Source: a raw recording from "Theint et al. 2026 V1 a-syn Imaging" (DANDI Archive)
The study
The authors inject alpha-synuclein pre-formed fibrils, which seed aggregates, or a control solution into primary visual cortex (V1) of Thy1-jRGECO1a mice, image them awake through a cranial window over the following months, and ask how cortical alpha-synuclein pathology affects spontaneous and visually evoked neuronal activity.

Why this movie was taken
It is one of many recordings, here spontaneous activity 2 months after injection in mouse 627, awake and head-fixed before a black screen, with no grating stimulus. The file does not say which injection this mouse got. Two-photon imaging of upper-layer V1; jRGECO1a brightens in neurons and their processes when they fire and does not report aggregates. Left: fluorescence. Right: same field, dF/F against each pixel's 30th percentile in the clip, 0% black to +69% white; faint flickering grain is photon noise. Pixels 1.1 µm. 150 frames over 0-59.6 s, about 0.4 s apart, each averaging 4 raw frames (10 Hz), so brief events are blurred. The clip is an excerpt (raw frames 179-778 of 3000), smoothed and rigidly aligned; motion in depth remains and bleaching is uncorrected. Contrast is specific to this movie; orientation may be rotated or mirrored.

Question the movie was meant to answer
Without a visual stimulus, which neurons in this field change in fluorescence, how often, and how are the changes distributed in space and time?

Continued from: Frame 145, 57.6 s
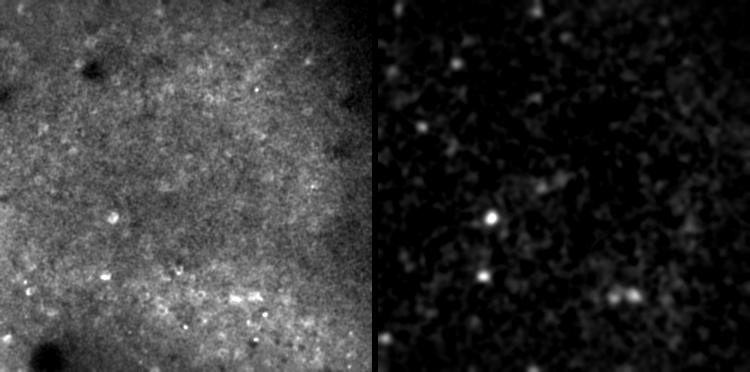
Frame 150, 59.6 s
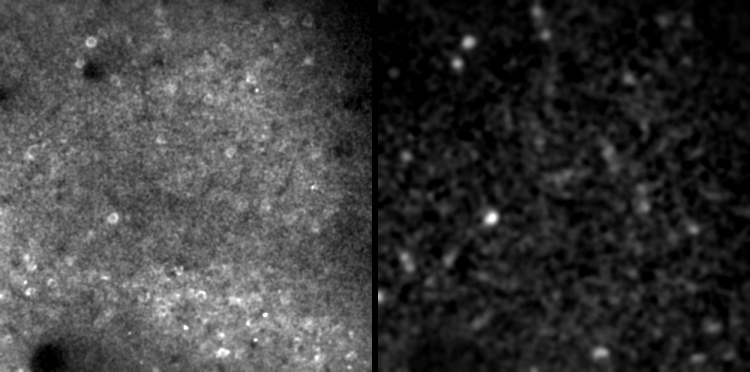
Firing drains cell by cell, then signal returns across the field as the clip ends. The mid-field soma strong at 57.6 s dims in steps through 58.8 s, and the border cell outlasts it slightly; such graded declines fit calcium clearance. In the band pair, one soma rebrightens at 58.4 s while its neighbour stays faint, probably from added spikes. A far-margin band cell rises weakly at 58.4 s, peaks at 58.8 s and is almost gone by 59.2 s, when nearly the whole patch is silent.

By 59.6 s neuropil rises almost everywhere, the mid-field soma is strong again, and two somata beside the small vessel and one band cell brighten. Shared arousal-related or recurrent input could drive this. However, the mid-field and vessel-side rings and a thin vessel-like line reappear together, so refocusing probably contributes and renewed firing is uncertain.

Over the minute, brief, sparse firing by changing sets of neurons dominates, with occasional local clusters; the broad neuropil swings remain hardest to separate from movement.

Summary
Excitatory neurons in this patch of V1 fire mostly in brief, sparse bursts. On average about four somata stand clearly above their surroundings in a frame (0-18), and roughly three quarters of episodes last a single 0.4 s frame. With only a black screen to see, recurrent, thalamic and arousal-related inputs probably bring different cells to threshold at different times. Neighbouring groups interrupt this pattern at 5.6, 24.0, 40.8 and 48.0-48.8 s, but their members soon diverge. Broader activity appears around 9.6-10.8, 20.4, 29.2 and 34.8-35.2 s. Near-silent periods come at about 4.0, 12.4, 16.8, 26.8-27.6, 32.0, 44.0-44.4, 51.6, 53.6-54.4 and 59.2 s. Neuropil rises and falls with the number of active somata, so much of its swing is probably real shared activity. The resting, inactive structure shows a sustained displacement at 34.8-37.2 s and a further change around 56 s, with a partial return toward the displaced view at 57-58 and 59.6 s; there depth movement probably hides some cells and exposes others. Overall brightness also sinks by about 10% over the minute, so against one fixed baseline early neuropil looks higher and late lulls deeper.

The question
The movie answers this partly. Somata across the whole field change, in the ring-cell band, mid-field, the margins and beside the small vessel. Most sites stand out only one to five times in the minute. The exceptions include the two somata flanking the small vessel, which are separate cells: one is raised about 13 times (among them 0, 4.8, 8.4, 20.4, 29.2-30.4 and 55.6 s), the other about 10 (among them 5.2, 25.2, 30.4, 49.6-50.0 and 55.6 s). Single cells dominate at 16.0 and 30.0 s, a local group at 48.4 s and a broad set at 29.2 s; no single burst recruits all visible somata. Exact rates and synchrony remain unresolved because of depth motion, 0.4 s averaging and one minute of data. Without known injection identity, the movie cannot test a pathology effect.

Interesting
1. The two somata flanking the small vessel are the most often active and may be linked: in six of the second cell's ten episodes the first was raised within the preceding 0.8 s, against about three expected by chance. Their recurrence is fairly certain; the link was noticed afterwards and is only suggestive. Traces over the full recording and paired recordings would test it.

2. Neuropil follows somatic firing closely overall (correlation about 0.67, without lag), while the compact persistent spots keep nearly constant contrast, which argues against a simple change in illumination. Neuropil in mouse V1 is known to be coherent over at least 200 µm [PMC5519560]. At 55.2 s it rises without a strong soma, and both vessel-side somata fire 0.4 s later, as expected if shared input precedes spiking. Confidence is moderate. A calcium-insensitive reference and separately labelled axons would help.

3. The frames at 35.2 and 57.6 s share nine active sites, more than shuffled data give. Spontaneous ensembles are known in this cortex [PMC8376248], but the tissue appears displaced at both times, so the same depth may simply have been revisited. Volumetric imaging would decide.

4. Several compact bright spots in the ring-cell band persist throughout with little change. They might be sensor accumulated in lysosomes, as reported for jRGECO1a [PMC4846379] and for Thy1-jRGECO1a lines [PMC6181368], or autofluorescent lipofuscin. Persistence is clear; identity is a guess. Spectral imaging and LAMP1 staining could distinguish these, with control animals testing any link to injection.

